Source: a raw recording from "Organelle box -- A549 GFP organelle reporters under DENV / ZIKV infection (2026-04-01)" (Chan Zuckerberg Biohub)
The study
Live A549 human lung adenocarcinoma cells, each well carrying one GFP-tagged organelle marker (SEC61B, TOMM20, EEA1 or CLTA), were imaged in 3D every 6 h on a spinning-disk confocal, in replicate wells left uninfected or infected with Dengue or Zika virus.

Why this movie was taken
It is one of many fields collected to compare organelles across conditions, not chosen for what it shows, and may be uneventful. This field is from Zika well B6. Left: GFP-tagged TOMM20, mitochondrial outer membrane, as a maximum projection that may not span the full cell depth (gamma 0.7, reduced in size; brightest parts can saturate). Right: label-free phase, one plane, reconstructed from brightfield. 0.352 µm per pixel. Four frames, at 0, 6, 12 and 18 h after the first; filming began a few hours after virus addition, exact delay and dose not given. No channel reports which cells are infected. Cells can move, divide or detach unseen between frames. Bleaching, drift and focus are uncorrected. Other listed movies, including uninfected and Dengue fields, share the marker, layout and fixed contrast; fields of one well may overlap and are not independent replicates.

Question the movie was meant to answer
In a Zika-infected well, do the distribution, shape or brightness of the mitochondrial marker, or the appearance and number of cells, change over 18 h, and does any change differ from uninfected or Dengue-infected wells?

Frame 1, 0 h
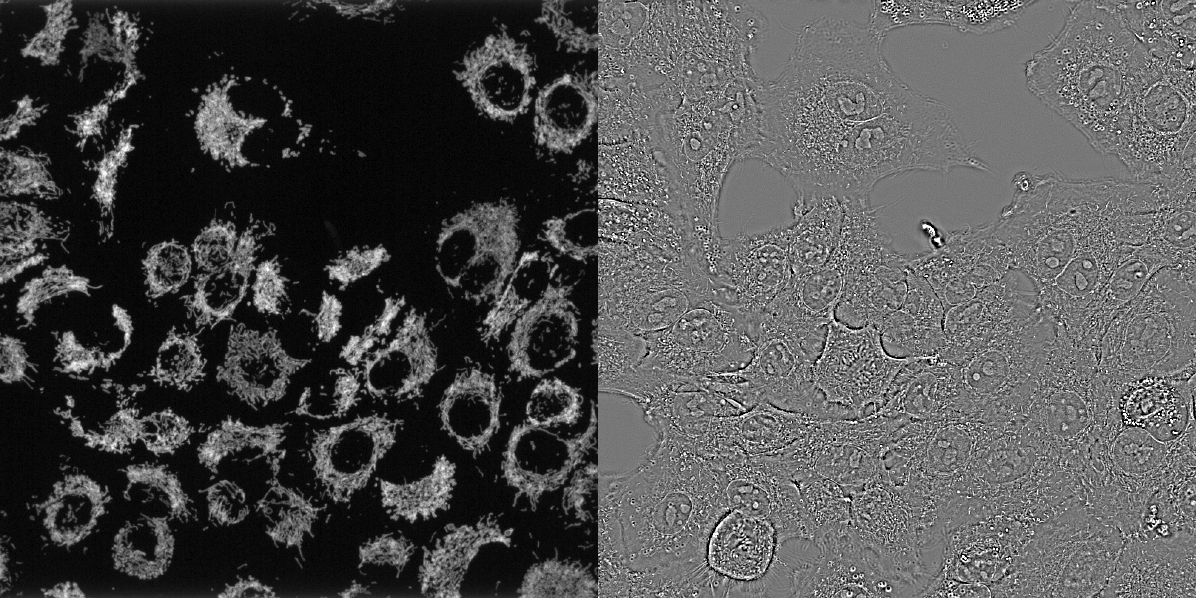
These are A549 lung epithelial cells with GFP on TOMM20, a receptor of the outer-membrane import complex, so the marker outlines each cell's mitochondria. Mitochondria constantly fuse, divide and travel along microtubules, balancing long tubules against short fragments, and they also host MAVS, which relays RNA-virus sensing to interferon. Zika replicates in remodelled ER membranes, which contact mitochondria; other studies report elongation or fragmentation, depending on the cell type (fragmentation after 24 to 48 h in neural and retinal cells: PMC7785723, PMC7381349), and often cell death later. The movie asks whether mitochondrial shape, position or abundance, and cell survival, shift over 18 h.

At this first time point, already hours after virus addition, the cells look largely healthy: they form a nearly continuous, spread sheet with clear nuclei and nucleoli and a few open gaps. Most keep tubular mitochondria around the nucleus. Some gather them to one side in a crescent, and the empty side of the crescent is occupied by the nucleus itself. Two cells appear binucleate: one bordering the upper gaps has a dense crescent wedged between its nuclei and short pieces along their far rim, and a dimmer one in the sheet below has two touching nuclei. In infected A549 cells, Zika replication vesicles also cluster on one side of the nucleus (PMC13288479), but uninfected fields of this experiment have similar crescents, so ordinary polarity is enough to explain them. One retracted, sharp-edged cell still has separate tubules. Of two rounded cells, one trails retraction fibres, and its mitochondria surround a cleared centre, so it is probably in mitosis; the other is granule-rich, with a mitochondrial ring still around its nucleus.

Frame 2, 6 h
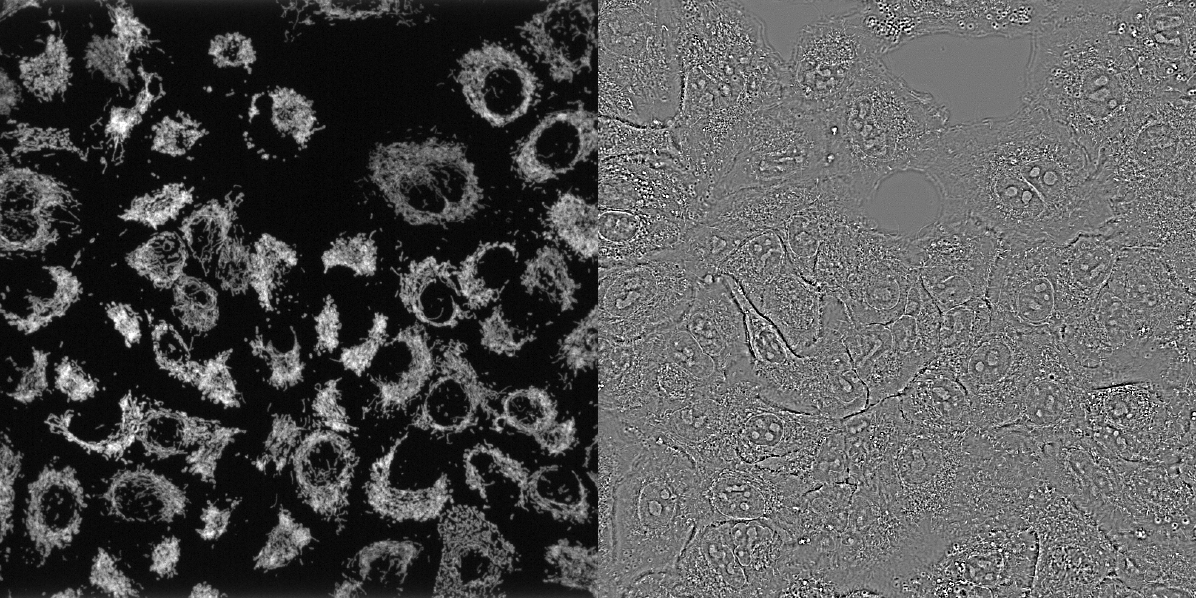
The cells keep migrating and spreading, with no sign of widespread death: the sheet has narrowed its upper openings and filled the gap at one side, so open substrate has dropped from about 6% of the field to about 2%, and most nuclei still have distinct nucleoli. The two rounded cells have met different fates. Where the probable mitotic cell stood, two flat cells now lie side by side with paired nuclei and a compact mitochondrial cluster each, which makes completed division and respreading the best reading, although the division itself fell between frames. The granule-rich cell has probably flattened in place: a granular cell still sits there, with a dark edge, a clear nucleus and the same perinuclear mitochondrial ring.

The mitochondria remain abundant and mostly tubular, with long threads crossing over or under nuclei in several cells and no clear overall change in TOMM20 signal. Several cells hold them in compact, dense clusters, probably reflecting crowding, recent division or cell shape. Crescents persist, and a cell near the top carries a rounded mass on one side of its nucleus, with short pieces strung along the nucleus's far rim; the dark area between is the nucleus, so no displacing viral compartment is needed. The dim binucleate cell has probably moved about 30 µm to the edge of the shrinking openings, its nuclei still pressed together. So far there is no field-wide fragmentation, and nothing here is attributable specifically to Zika.

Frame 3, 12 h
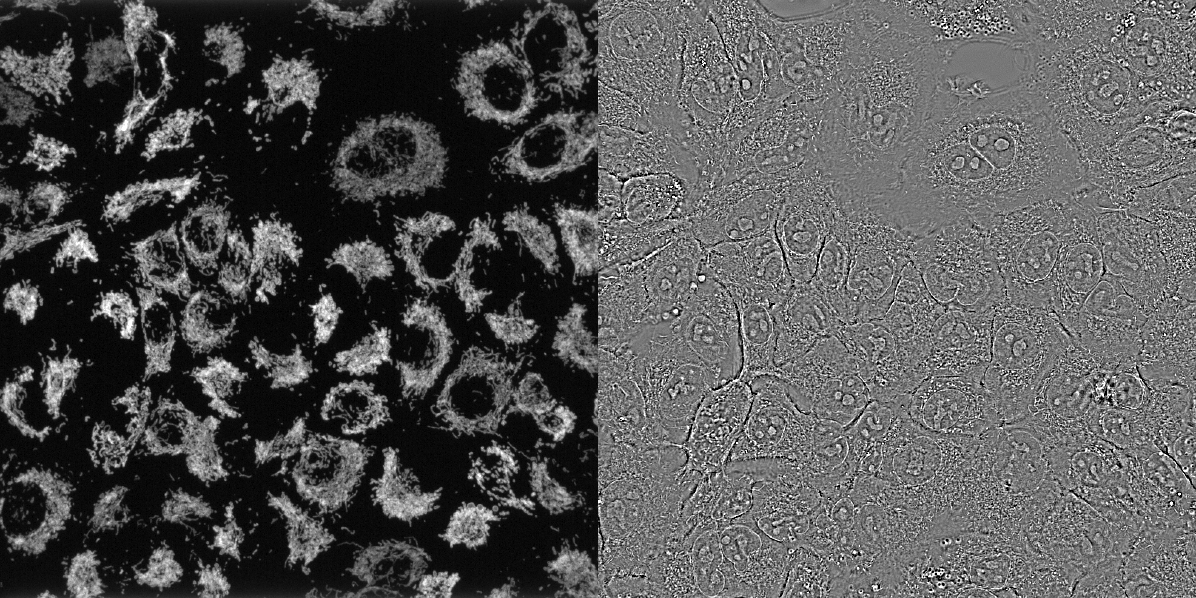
The sheet keeps closing by migration and spreading: the round opening beside the large binucleate cell is gone and the larger one above it has shrunk. That cell has moved about 20 µm into the space, its two nuclei still closely apposed and ringed by mitochondria. Most nuclei and nucleoli remain distinct, so there is no widespread death. A compact, granular patch lies against a rounded nucleus on the right, about where the granule-rich cell was earlier. Tubular mitochondria are intact in the cells beside it, so the patch could be that cell's granules, gathered together, or debris; a dying cell is less likely but not excluded.

Mitochondria are repositioned as cells change shape. One compact cluster has probably stretched into a band along its cell's long axis, consistent with transport along reoriented microtubules. In the crowded group, long threads still cross some nuclei and one cell now has a crescent, while one cell lower right has coarse, separated mitochondria. Fission, altered transport or changed cell height could explain these local differences. TOMM20 brightness shows no field-wide loss. The mass with scattered fragments near the top persists, again on one side of a nucleus, and needs no viral cause.

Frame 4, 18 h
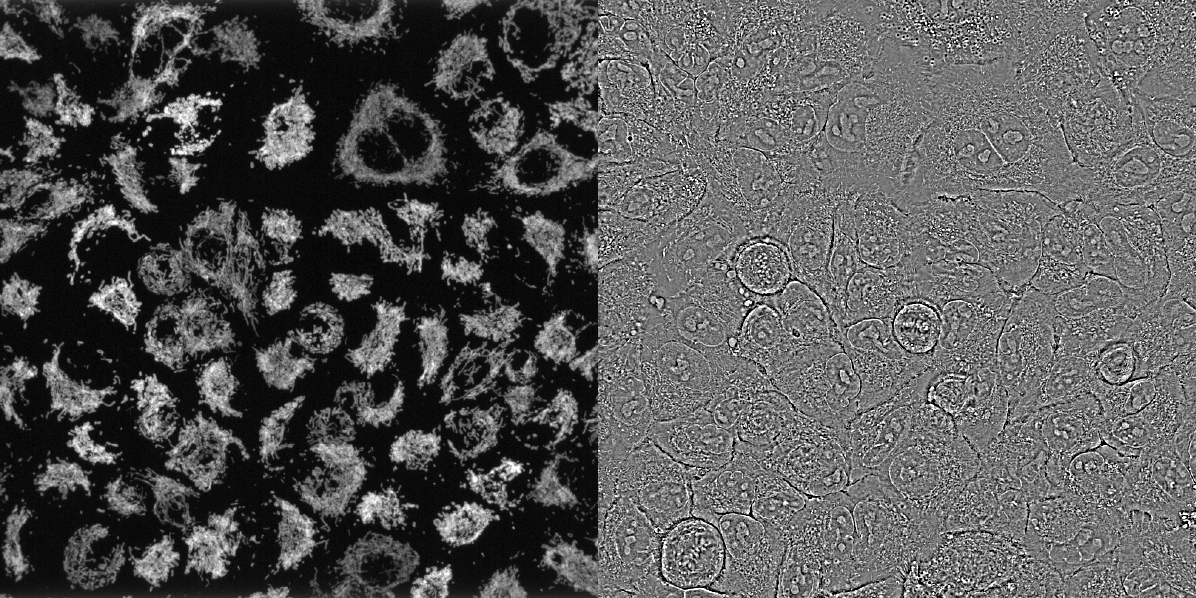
Several cells have rounded up within the sheet, and three are probably in mitosis: the round cell near the centre, a larger one at lower left and one beside the crowded group each have a band across the middle in phase, consistent with a metaphase plate, and mitochondria kept around a cleared interior. In other dividing cells, CDK1 drives DRP1-dependent fission, and the spindle region excludes mitochondria. Here the central cell has short pieces, while the other two keep many tubules, so fragmentation is uneven. A smaller rounded cell and a half-rounded one have no clear plate and still have distinct mitochondria; the half-rounded cell has a blebbed margin, so early death is possible there. The beads beside the dividing cell near the crowded group resemble beads already lying there at 12 h, so they are weak evidence of death.

Migration and spreading have closed the upper opening, and the binucleate cell remains intact. The compact granular patch is no longer evident, so its fate is unknown.

Mitochondrial form now differs sharply between neighbours: long aligned threads in the crowded group, a thin crescent around a nucleus, and coarse, bright fragments between two nuclei in an upper cell or a closely paired couple. Stress, fission, recent division or infection could explain the fragments. Over 18 h, most cells retain their networks without field-wide loss of TOMM20 or widespread death. Uninfected fields of the experiment also show crescents, compact clusters and scattered cells with coarse mitochondria, so nothing here can be assigned to Zika.

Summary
These A549 cells behave as a growing epithelial sheet whose mitochondria are rearranged by motors, microtubules, fusion and fission as cells move, crowd and divide. At 0 h, spread cells bordering open gaps mostly carry tubular TOMM20-marked mitochondria around their nuclei, some in one-sided crescents that leave the nucleus bare on the other side. By 6 h the sheet has spread into much of the open space. One rounded cell has been replaced by a pair of flat cells, probably its daughters, and another, granule-rich, has probably flattened in place. By 12 h the remaining openings have shrunk further, and one cell at lower right has coarse, separated mitochondria. By 18 h the sheet is closed and more crowded. Many cells hold smaller, denser mitochondrial clusters, consistent with smaller cell footprints. Several cells have rounded; three have a probable metaphase plate and mitochondria around a cleared interior, as expected when the spindle excludes organelles. One half-rounded cell has a blebbed margin and may be dying. Long tubules persist in several neighbours, so fragmentation is not general.

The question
Partly answered. Mitochondrial distribution and shape do change: perinuclear rings prominent at 0 h give way in many cells to compact clusters and crescents at 12 and 18 h, and a few cells contain coarse, bright mitochondria. TOMM20 shows no field-wide loss: mean signal within mitochondria rises by less than 10%, and the area they cover grows from about 30% to 42% of the field as cells fill it. Cell number rises, from roughly 50 to 75–80 by eye, as open substrate falls from about 6% to none, through division, immigration or both, and nuclei mostly remain distinct. Two uninfected fields (one out of focus at 6 h), one field from each of two Dengue wells and one from the other Zika well also gain cells or mitochondrial coverage and close gaps, with no widespread death. Uninfected cells show the same crescents, compact clusters and occasional coarse mitochondria. Mean mitochondrial TOMM20 brightness between 0 and 18 h changed by about 6% or less in the Dengue, other Zika and one uninfected field, and fell by about a fifth in the other uninfected field, so this field's small rise lies within field-to-field variation. No change specific to Zika is apparent, and crowding could explain most of the compaction. With so few fields, different starting densities and infected cells unmarked, a modest effect or one confined to a minority of cells is not excluded.

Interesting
1. A large binucleate cell, traceable from 6 to 18 h and probably the dim one already present at 0 h, keeps two apposed nuclei inside one broad mitochondrial ring while it moves some 50 µm into the closing gap and then stops. Failed cytokinesis or cell fusion could produce it. I am confident of the two nuclei, but not of their origin or any viral link. Minute-scale imaging with nuclear and membrane markers, plus counts in uninfected wells, would test this.

2. Coarse, bright mitochondria occur in a lower-right cell at 12 h and near the same place at 18 h, and in an upper cell, or a paired couple, with two nuclei at 18 h. Swelling, fission, recent division or early stress could explain them; similar cells in uninfected fields argue against a Zika-specific cause. The morphology is moderately certain, the continuity tentative. Viral envelope staining, a membrane-potential dye and a caspase reporter would separate infection from general stress.

3. Cytoplasm at the top edge contains many round vesicles from 0 h onward. Lipid droplets or vacuoles are plausible. Cells in an uninfected field carry clusters of even larger vesicles throughout, so infection is not needed to explain them; in other cell lines Zika lowers lipid-droplet number (PMC7381349). The vesicles are clear, their identity unknown. Lipid and lysosome dyes with viral staining would test this.

